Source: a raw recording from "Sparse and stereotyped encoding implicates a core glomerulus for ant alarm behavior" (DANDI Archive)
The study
The authors image odour-evoked calcium signals in the antennal lobe, the brain's first smell centre, of living clonal raider ants (Ooceraea biroi). They ask how alarm pheromones are represented across its glomeruli and how alike this is between individuals.

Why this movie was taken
It is one of many recordings in which different ants receive alarm pheromones, general odorants or paraffin oil (control), so that responses can be compared; it was not chosen for what it shows. A worker 97-104 days into adulthood expresses GCaMP6s in olfactory sensory neurons (ObirOrco-QF2, 15xQUAS-GCaMP6s; also ie1-DsRed); glomeruli, where their axons end, brighten as calcium rises. The alarm pheromone 4-methyl-3-heptanol (3%) is given from 2.3 to 7.3 s. Right antennal lobe, up lateral, right anterior (the picture may be rotated or mirrored). Two-photon maximum projection of 8 of 33 planes, 15 µm apart, 35-140 µm deep; 40 volumes, about 1.2 s apart, 0-47.18 s; 0.385 µm per pixel. Left: fluorescence, dim planes brightened. Right: largest dF/F among the planes against the first two volumes, black 0% or less, white +161%; falls are not shown. Sideways movement was corrected; tissue movement or depth drift can still cause speckle, patches or bright edges. Depth is lost in the projection.

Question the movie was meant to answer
Does fluorescence in the antennal lobe change around the odour stimulus, and if so where, when and for how long?

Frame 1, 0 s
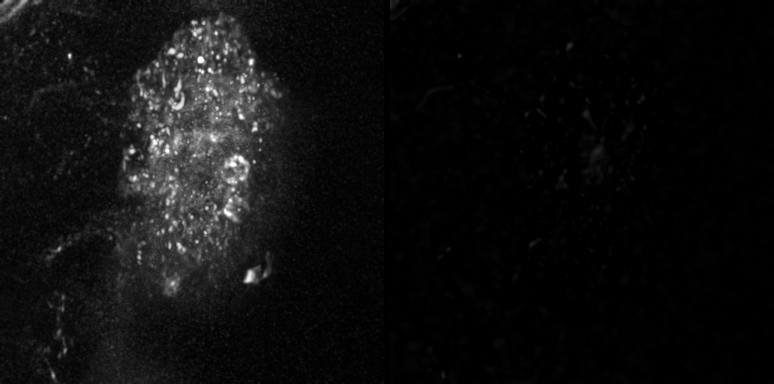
The antennal lobe sits at rest here, two seconds before the alarm pheromone arrives. Olfactory sensory neurons in the antenna send axons into this lobe, where they end in glomeruli. From other work in insects, neurons sharing a receptor generally converge on the same glomerulus, and clonal raider ants have about 500 of them. Odour opens receptor-Orco cation channels in the antenna, spikes travel down the axons, and calcium enters their terminals. Because GCaMP6s is in these neurons, the movie reports input to the lobe rather than the output of projection neurons. The test is whether 4-methyl-3-heptanol, a volatile that warns nestmates, drives a few glomeruli or many, and for how long.

Resting GCaMP6s fluorescence already outlines the lobe as an elongated neuropil. Two rounded units along one margin have brighter rims, as expected of glomeruli whose sensory axons end mostly in an outer shell. The many bright puncta may be axon swellings or autofluorescent granules; their brightness alone does not show activity. dF/F is near zero throughout, with a faint central patch and scattered specks. As this volume is itself part of the baseline, these are probably small fluctuations or movement, though weak spontaneous firing is possible.

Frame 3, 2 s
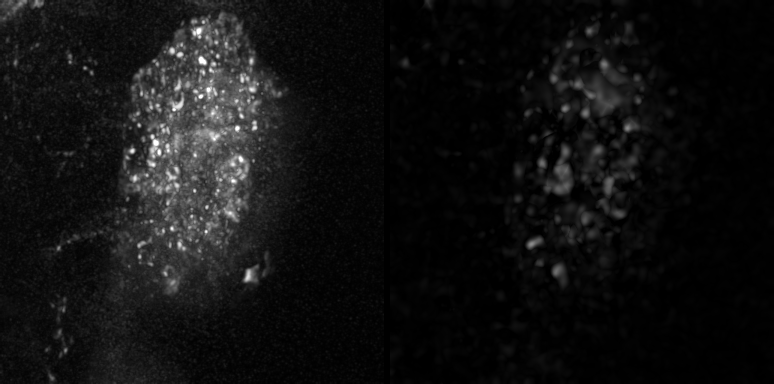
The lobe has probably shifted in depth just as the odour valve switches, so this first widespread rise is better read as movement than as a sensory response. After a quiet second volume, scattered spots and several broader patches reach modest positive dF/F across much of the neuropil. Resting anatomy changes at the same moment: the two rounded marginal glomeruli lose part of their rims, a curved bright process shortens, many puncta rearrange, and structures outside the lobe change too. Calcium entry would brighten axon terminals without reshaping them. Several other trials, in this ant and in others, show a similar step at about this moment, so the change in air flow over the antennae is a likelier cause than a chance movement or an alarm reaction.

Receptor neurons are probably not yet driven by the pheromone. This volume starts about 0.1 s after nominal onset, but vapour still has to travel to the antenna; with a closely similar set-up, calcium responses were typically not yet detected in the first five volumes (PMC11265976), and in this same ant 4-methyl-3-hexanol began to light up glomeruli only around 7 s. The broader lateral and mid-lobe patches therefore come early for odour input. The near-zero dF/F before was partly built in, since both volumes form the baseline.

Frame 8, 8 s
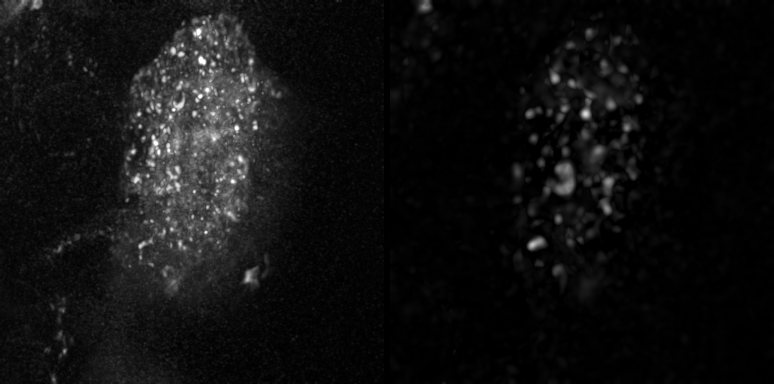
The lobe stays displaced through the nominal odour pulse, and clear receptor input is only now beginning. A faint, smooth patch appears at the medial end in the volume starting at 8 s, where there was almost nothing before. In a repeat of this odour in the same ant a patch appears there in the same volume, and with 4-methyl-3-hexanol about one volume earlier, so receptor axons there are probably starting to carry calcium as the vapour reaches the antenna.

The broad lateral patch is a weaker candidate. It was already raised in the first volume after valve opening, holds at about 30% through the pulse and falls by nearly half at 8 s, while the mid-lobe patch and small spots stay up. That early fall could reflect receptor neurons quietening. However, the patch follows the change in resting anatomy closely, and in the repeat trial it did not fall until the spots did. Planes within a volume are scanned one after another, so different depths can also register the same movement at slightly different times. A spot outside the lobe is raised as well, and the marginal rims remain weak, as expected of displaced tissue.

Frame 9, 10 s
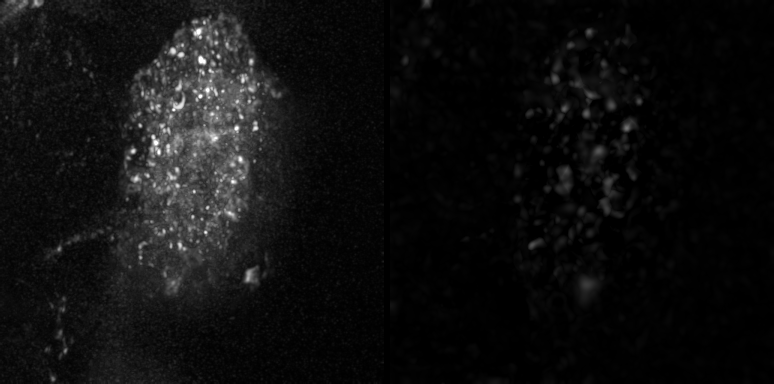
A glomerulus-sized region at the medial end is now taking up calcium, and this is the most convincing odour response so far. Its smooth patch nearly doubles from 8 to 10 s, to about 20%, while most of the lobe dims. A repeat trial in this ant gives the same patch at the same time, and a different ant given 12% of this pheromone brightens near the medial end on the same schedule with little movement. Appearing 1-2 s after the nominal end of the pulse, it is probably a response to late-arriving vapour rather than an off-response. A smaller unit on the anterior side of mid-lobe also edges up against the general fall; 4-methyl-3-hexanol strongly activates the same site, so it may be a second responding glomerulus, with lower confidence.

The rest of this interval is mostly recovery from movement. Most raised spots dim together and in place, as does the spot outside the lobe, while the curved process beside the lobe looks more continuous again. Closing calcium channels and clearance could dim axon terminals, but would not restore anatomy or affect structures outside the lobe in step. The mid-lobe crescent and the lateral region fall too, which favours displacement for both.

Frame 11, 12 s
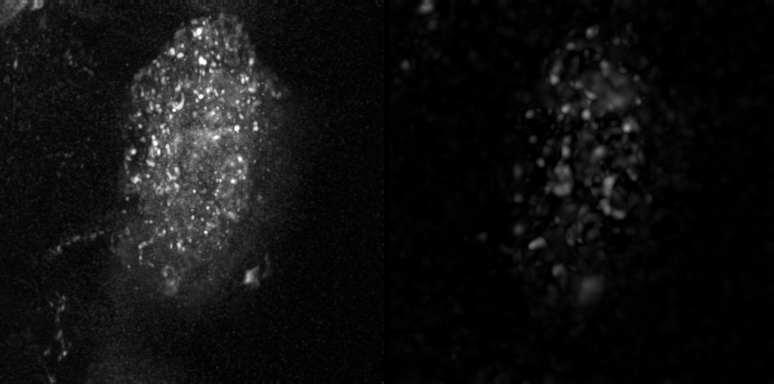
The medial glomerular input has reached its plateau while the tissue moves again around it. The patch rises to about 24% at 11 s and holds at 12 s, through one volume when the small spots are low and another when they rise. This independence from movement, with its repeat in other trials, makes a local calcium signal in receptor axons the best reading. The small unit on the anterior side of mid-lobe also stays raised through both volumes, as a possible second responder.

The lobe has shifted away from its baseline position again by 12 s. Small spots and the mid-lobe crescent re-brighten in their former places, the spot outside the lobe rises with them, and a marginal rim and the curved process weaken. The lateral region more than doubles in the same volume. It had gained only slightly at 11 s, a head start too small to separate from movement reaching some depths first, so its return does not by itself show renewed receptor firing.

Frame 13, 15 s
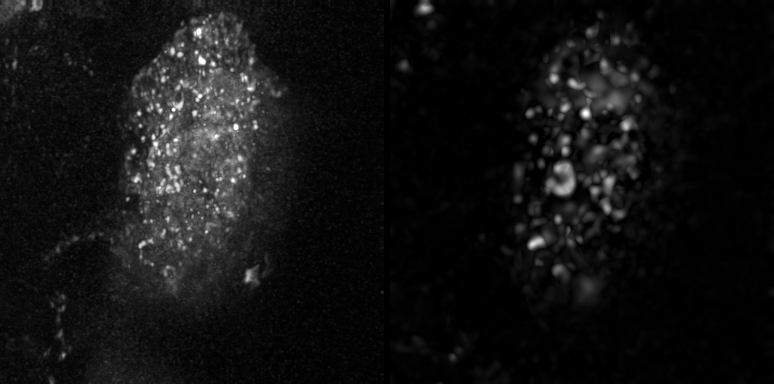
The medial receptor axons hold their calcium signal steady, at about 23%, while nearly everything else climbs. Sustained input 7 s after the nominal end of the pulse suggests that pheromone is still reaching or leaving the sensilla, or that the neurons fire on beyond the stimulus.

One glomerulus-sized unit on the posterior side of mid-lobe now stands out for a different reason. Its patch rises steadily and resolves into a nearly closed shell around a dim core. Receptor axons ending in a glomerulus's outer shell would give this shape if calcium rose in them. A glomerulus moving into the sampled depth would give it too, and this is more likely: small spots across the lobe climb in step, as do the spot outside the lobe and segments of the processes beyond it, while the curved process beside the lobe changes course. The steady climb suggests drift away from the baseline position rather than a single twitch.

The lateral region rises along with these spots and spreads slightly, so drift explains it more simply than lingering odour.

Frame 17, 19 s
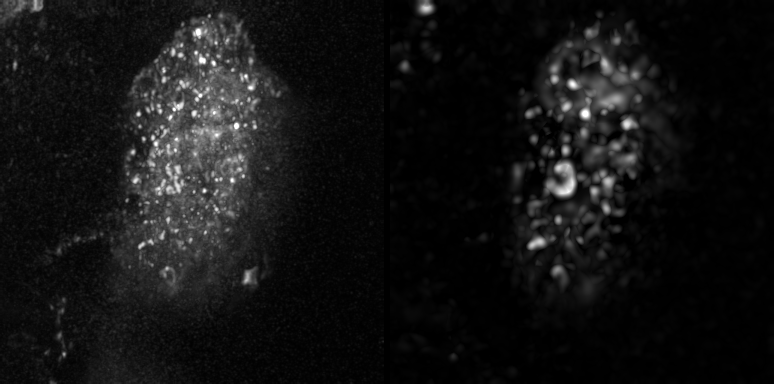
The medial response begins to subside. Its patch eases from about 23% at 16 s to 18% at 19 s, a gradual decline that continues through the volumes before 19 s as well as at the small shift then. Receptor firing is probably waning as pheromone clears. GCaMP6s usually decays within a few seconds, so a signal this long needs continuing input rather than leftover indicator.

The lobe meanwhile keeps drifting slowly from its baseline position. The shell-like mid-lobe glomerulus and most small spots change little from 15 to 18 s, but the spot outside the lobe climbs further. At 19 s the shell and several spots brighten in one step, while a small ring near the medial end looks more complete and the bright structure beyond the lobe changes outline, as expected of another small shift. The lateral region rises by the same kind of step, so its raised signal, about 12 s after the nominal end of the odour, is mostly explained by displaced tissue.

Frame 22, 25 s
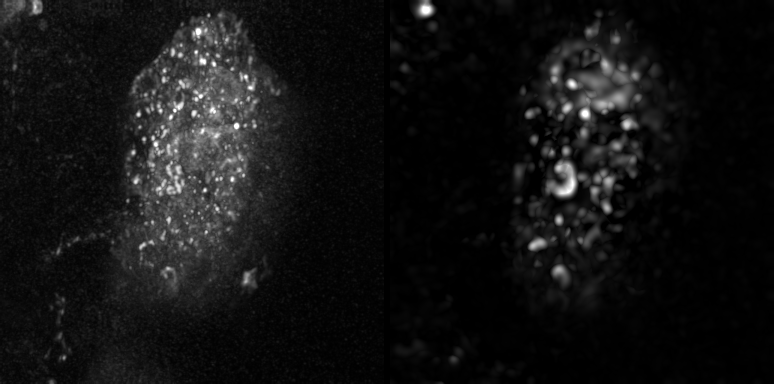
The medial receptor axons continue to lose calcium, from about 18% at 19 s to 13% by 25 s, roughly halfway back to the low level seen just before the response. There is no real return of this patch within the interval; volume-to-volume differences are only a percent or two. A decline over many seconds fits odour clearing slowly from the sensilla or firing that outlasts the pulse.

The lateral region gains a further bump at 23 s, strongest for a single volume as a band along its inner border, and stays a little above its earlier level afterwards. Neighbouring small spots change little, so brief receptor-neuron firing is possible. The shell-like mid-lobe glomerulus dips slightly just before, however, so a slight tilt or depth shift of a lobe already out of place could also do it. Coming about 16 s after the nominal end of the odour, the bump has no clear link to the pheromone.

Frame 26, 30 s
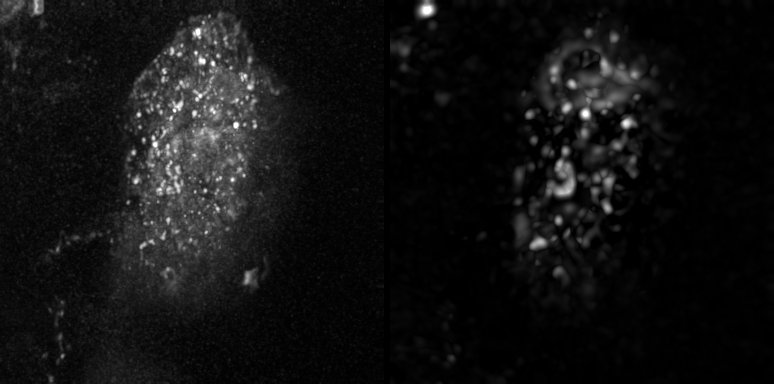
The tissue shifts partly back at 28 s, which lowers much of the raised pattern at once. The lateral region, its inner band, the shell-like mid-lobe glomerulus, the small medial ring and many small spots all step down in the same volume, and resting anatomy moves slightly toward its starting state. Falling calcium in separate glomeruli would not be expected to keep step with structural change, so the lateral decrease is probably movement rather than receptor axons quietening. A faint arc on the posterior side of the lateral region remains around a dark core that has brightened little since the first shift.

The medial patch slides on from about 13% to 10% without a matching step, completing most of its slow decline about 23 s after the nominal end of the odour.

A soft patch on the posterior margin, toward the medial end, emerges by 27 s and is strongest at 30 s. Spontaneous receptor-neuron firing could cause this, but so could movement of dim tissue; its timing gives no clear link to the odour.

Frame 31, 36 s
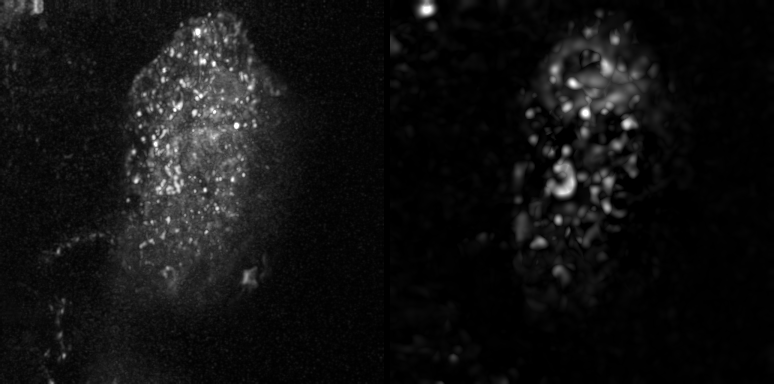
Another small movement reshapes the lateral end at 31 s. A band along the region's inner, anterior border brightens abruptly, but several small spots, the shell-like mid-lobe glomerulus and the posterior arc of the lateral region dip in that same volume and recover in the next. Opposite changes side by side, lasting one volume, look more like tissue tilting through the sampled depths than like local receptor firing, although some firing is not excluded. The lateral region as a whole then stays above its 30 s level, with its band fluctuating, so this was a step with flicker rather than a brief rise and recovery.

The shell-like mid-lobe glomerulus brightens again by 33-34 s and stays bright, with its outline unchanged, as expected of tissue moving slightly within a displaced position. The posterior-margin patch weakens around 33 s and partly returns by 36 s, so it is no lasting late response. The medial receptor axons have almost finished their decline, at about 8-10%, close to the level before their response.

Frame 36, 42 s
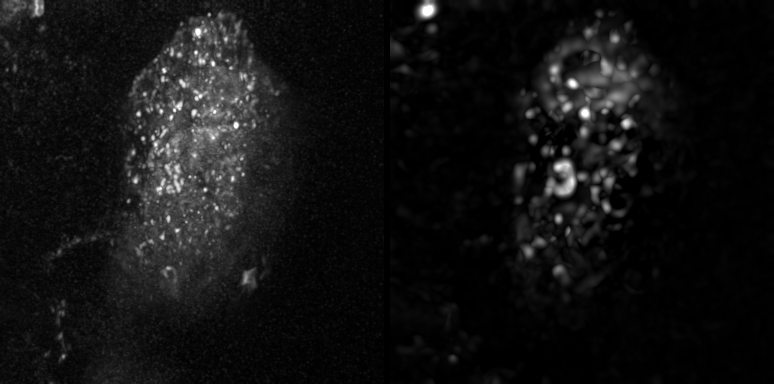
The lobe is nearly steady over this interval, and the pheromone response has ended: the medial patch shows only its low residual level. The lateral region has no further clear bump, and signal there stays raised through 42 s, nearly 35 s after the nominal end of the odour. Continued firing on lingering odour would be expected to wane, as the medial signal did. A plateau this long, with small spots and the spot outside the lobe also holding, fits tissue resting away from its baseline depth better, although tonic receptor-neuron firing is not excluded.

The shell-like mid-lobe glomerulus and the small ring near the medial end change slightly in outline, as they did together at 19 s and 28 s, so another slight depth shift is the simplest cause. The posterior-margin patch fades from 39 s while a neighbouring spot breaks into smaller ones; that reshaping suggests movement there rather than receptor axons simply quietening.

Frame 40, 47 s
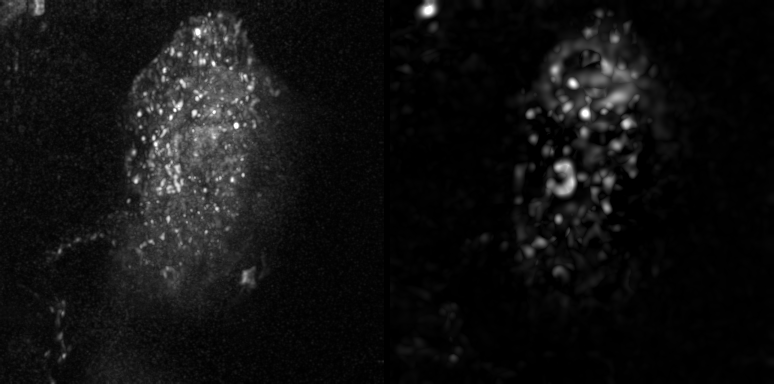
The lobe ends the recording still displaced, with no new widespread input. The lateral region stays raised 40 s after the nominal end of the pulse. Its inner, anterior band is somewhat stronger at 44-45 s, dips at 46 s and recovers at 47 s, a flicker too small to call a calcium event. The shell-like mid-lobe glomerulus, most small spots and the spot outside the lobe hold their places. The small medial ring looks less complete in the resting anatomy by 47 s, so slight tissue movement probably continues.

Overall, the best candidate for odour input is the medial patch. Receptor axons there brightened from 8 s, peaked at about 24% around 11-16 s and declined over the following 15 s or so, independently of the lobe's movements; it is now back near the level seen just before the response. Repeats in this ant and a similar response in another ant support it. A small unit on the anterior side of mid-lobe may have joined in. The lateral, shell-like and spot signals follow displacement, so any calcium in them cannot be separated here; a paraffin oil trial in this ant would show what the air switch alone does.

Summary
Receptor neurons in the antenna send axons to glomeruli in the antennal lobe; when they fire, calcium enters their terminals and GCaMP6s brightens, so this movie reports sensory input. At rest (0 s) the lobe was quiet relative to its own baseline. As the odour valve switched at 2 s the tissue moved, and scattered spots and a lateral patch rose with it. From 8 s a smooth, glomerulus-sized patch at the medial end brightened, most clearly at 10-11 s, when most of the other signal fell as the tissue partly returned. It held at about 23% until 16 s, then declined to near its earlier level by about 32 s. From 12 to 19 s the lobe drifted away from its starting depth: two anterior-margin glomeruli lost their outlines while a shell-like posterior one appeared. Lateral and spot signals then stayed raised to 47 s, with a partial joint fall at 28 s; displacement explains most of this plateau.

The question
Yes, in a small part of the lobe. The best odour response is the medial patch: it starts about 6 s after valve opening, peaks at about 24% around 11-16 s, is halfway down near 23 s and is almost over by 32 s. A repeat of this odour in the same ant reproduces its place and time course, 4-methyl-3-hexanol gives it about one volume earlier, and another ant given 12% of this pheromone brightens near the medial end on the same schedule. It does not follow the movement. A smaller unit on the anterior side of mid-lobe may also respond (lower confidence). The stronger, widespread pattern, including the lateral patch during the pulse, rises and falls with changes in resting anatomy and with a spot outside the lobe, so it cannot be read as a pheromone response. One or two responding units fits the sparse coding of alarm pheromones found in this species (PMC11265976), although weak responses may be hidden by the movement.

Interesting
1. The medial response outlasts the 5 s pulse by about 20 s, longer than GCaMP6s decay alone would give. Pheromone may linger in the sensilla, or the neurons may fire on after it has gone (response: fairly high confidence; cause unknown). Recording vapour arrival beside the antenna, with single-sensillum spikes, would separate these.

2. The possible second unit edged up from 8 to 11 s as its surroundings fell, did the same in the repeat, and lies where 4-methyl-3-hexanol evokes a strong response. Receptor neurons there may be tuned to such alcohols but driven only weakly by 3% 4-methyl-3-heptanol (moderate to low confidence). Single-plane recordings over a range of concentrations of both odours would test it.

3. The lobe moved at valve switching, about 5 s before clear odour input, partly returned near 10 s, and moved in a similar sequence in the repeat trial. That suggests the change in air flow, or the ant's reaction to it, rather than alarm behaviour (moderate confidence). Filming the antennae and body during paraffin oil and no-puff trials, with a calcium-insensitive marker to track depth, would test this.

